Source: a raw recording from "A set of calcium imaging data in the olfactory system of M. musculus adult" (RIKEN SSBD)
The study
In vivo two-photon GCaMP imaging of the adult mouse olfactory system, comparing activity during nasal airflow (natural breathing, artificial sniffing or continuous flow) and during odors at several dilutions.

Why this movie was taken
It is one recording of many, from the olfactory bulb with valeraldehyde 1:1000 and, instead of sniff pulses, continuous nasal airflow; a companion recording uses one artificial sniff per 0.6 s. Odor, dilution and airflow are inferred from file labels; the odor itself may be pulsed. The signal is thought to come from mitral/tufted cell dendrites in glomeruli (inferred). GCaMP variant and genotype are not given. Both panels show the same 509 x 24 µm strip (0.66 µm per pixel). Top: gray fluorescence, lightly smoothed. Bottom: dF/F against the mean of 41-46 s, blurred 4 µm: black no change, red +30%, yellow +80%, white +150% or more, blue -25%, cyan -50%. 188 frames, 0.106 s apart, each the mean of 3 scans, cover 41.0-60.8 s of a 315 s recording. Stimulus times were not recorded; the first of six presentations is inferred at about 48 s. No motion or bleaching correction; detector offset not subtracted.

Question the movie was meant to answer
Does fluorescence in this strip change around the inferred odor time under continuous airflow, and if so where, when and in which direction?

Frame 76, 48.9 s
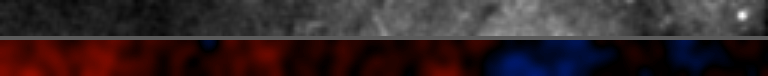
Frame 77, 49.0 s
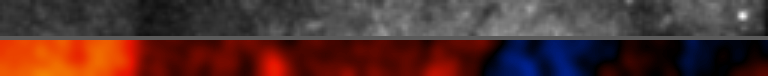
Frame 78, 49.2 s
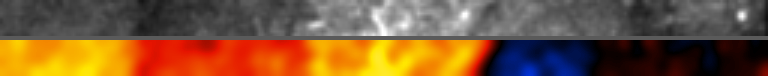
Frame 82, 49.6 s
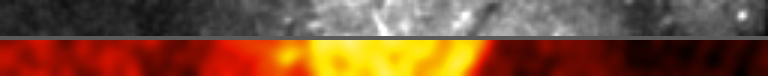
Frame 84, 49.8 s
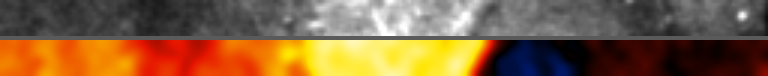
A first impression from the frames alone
Delayed glomerulus: dip, small rise, dip, then its main excitation as its neighbours shut off. Frames: it falls to about -9% at 49.0-49.2 s, rises to about +12% at 49.6 s, is low again at 49.8 s, then reaches about +34% at 50.4 s and +27% at 50.8-51.0 s, when the early territories are at or near baseline. Its rise begins while the bright neuropil is still above 100%, so release from inhibition that simply tracks the neighbour fits poorly. Inference: it may report odor offset, rebound after periglomerular inhibition, a slow low-affinity input, or input preferring another phase. The early dips are within its spontaneous range, so the late excitation is the firm part.

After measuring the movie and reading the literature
Glomerulus brightens late, as its neighbours fade
In a mouse smelling a brief odor, one cluster of brain connections brightens mainly as its neighbours go dark again, and it did so in both recordings that could be checked, but why it is late is not known.

The experiments that would separate the causes, varied odor duration and dilution, GABA block, axonal imaging and the other five presentations, are not in these files. What follows is a firm description with an open mechanism.

Neighbouring glomeruli answer the same brief odor at different times. Territories A and B and the bright neuropil C fire two bursts, at about 49.3 and 49.9 s. The broad glomerulus D stays near its resting level during each, gains 12% between them, then rises to +34% and stays up for about a second as the others shut off. The late rise is about 8 SD above D's normal fluctuation, and motion, saturation, repeated frames and light spread do not explain it. It occurs in 2 of 2 recordings, the second under periodic airflow (+41%). That is one glomerulus and two odor presentations.

Other parts are weaker. The early dip is matched by 2-5% of odor-free windows and disappears in the second recording once the airflow rhythm is subtracted. The small rise between bursts exceeds every odor-free frame in both recordings, narrowly. The two recordings correlate at 0.79, but the early part alone gives 0.49, which chance reaches 12% of the time.

I first read the late excitation as bursts at D's preferred sniff phase. Under periodic air D does oscillate opposite to A before odor, and its later peaks keep that timing. But subtracting the continuing airflow rhythm leaves one broad plateau, and in continuous flow the peaks are 0.85 and 0.42 s apart rather than 0.6 s. That reading is withdrawn as the main account.

The reader doubted release from inhibition because C was still above 100% when D rose. That does not follow: calcium signal lags firing, and C's estimated drive is past its second peak when D makes its late rise, whichever decay constant is assumed. Release or rebound stays the leading candidate, at about 40%. Against it, no inhibition is visible, D is low slightly before C rises, and D and A are opposite without odor. Residual low odor on a sensitive glomerulus, an offset response and a fixed long latency all remain possible. Both recordings start the late rise at the same time, so a fixed latency cannot be told from odor offset.

The nearest paper opened shows offset responses in juxtaglomerular neurons, tested with odor duration. Output neurons sensitive to falling odor and glomeruli suppressed at high odor are also in print, and glutamate imaging warns against assuming lateral inhibition. The source paper was not found; from memory it concerns airflow-driven glomerular phases. What is left is a repeated example, in one inferred mitral/tufted glomerulus, of a known kind of late response.

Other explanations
Not exclusive of one another.

1. Residual low odor acting on a sensitive glomerulus that is suppressed at peak odor (about 30%). For: excitation outlasts the neighbours by roughly half a second; such glomeruli are in print. Untested: one dilution.

2. Odor-offset response (about 20%). For: the largest response follows the last burst. Against: a small rise already occurs between bursts. Untested: one odor duration.

3. Slow or long-latency input from odor start (about 20%). For: the late onset is at 50.0-50.1 s in both recordings, which a fixed latency also predicts; the air-cycle-subtracted signal stays at +7 to +10% through the second burst. Against: in continuous flow D returns to -3 to -1% at that time.

4. Late preferred sniff phase alone (about 10%). For: D's phase under airflow is opposite to A's. Against: broad plateau after subtraction, and no 0.6 s spacing in continuous flow.

5. Motion, light spread, display (about 2%). Against: shift at most 0.3 px, opposite time course, repeat in the second movie.

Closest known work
Nearest opened: PMC3578271 (passages). Same: calcium rise after odor end beside odor-excited elements. Differs: juxtaglomerular neurons, and its latency was shown to follow odor duration, which is untested here. Left as new: only this timing in an (inferred) mitral/tufted glomerular signal, in one field.

Others, passages opened:
- PMC6397952: mitral/tufted cells that respond to falling odor concentration. Differs: spikes, concentration steps.
- PMC6597857: artificial inhalation, diverse mitral/tufted latencies, phasic suppression including by clean air. Differs: passages read do not describe excitation outlasting neighbours.
- PMC11908152: mitral/tufted glomeruli suppressed or non-monotonic with concentration, the sensitive ones most so; supports rival 1. Differs: passages read do not treat offset timing.
- PMC9145232: mitral/tufted coupling to 2-20 Hz odor pulses under roughly constant airflow. Differs: electrophysiology, no glomerular map.
- PMC8059884: suppression mostly already present in glutamate input; warns against assuming lateral inhibition.
- PMC8578712: circuit pharmacology of excitation and suppression; delayed responses described under blockers.
- PMC3610170: apparent offset responses from sniff bursts; less likely here if airflow is artificial, as inferred.
- Iwata et al. 2017: recalled, not opened.

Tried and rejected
- Sniff-phase-locked bursts as the main account (my first reading): withdrawn; see a check for the airflow subtraction and the unequal intervals in continuous flow.
- Early dip as real inhibition: not supported in either movie.
- Whole-trace correlation as proof that the full sequence repeats: rejected; early part r = 0.49, matched by 12% of odor-free alignments, and shifting by one frame still gives 0.69-0.76.
- The +14 and +11% peaks at 51.4 and 52.0 s in the periodic movie as odor responses: rejected, below the odor-free maximum of +22.4%.
- Motion: rejected. A first registration call failed on an argument and was rerun.
- Bleed-through: rejected by time course and row/column profile.
- Gray-panel dF/F: gives larger values (about +53%) from the display black level; color decoding used.
- Pre-odor 0.6 s rhythm in the continuous movie: not found (R2 0.05); the same measurement finds it in the periodic movie.

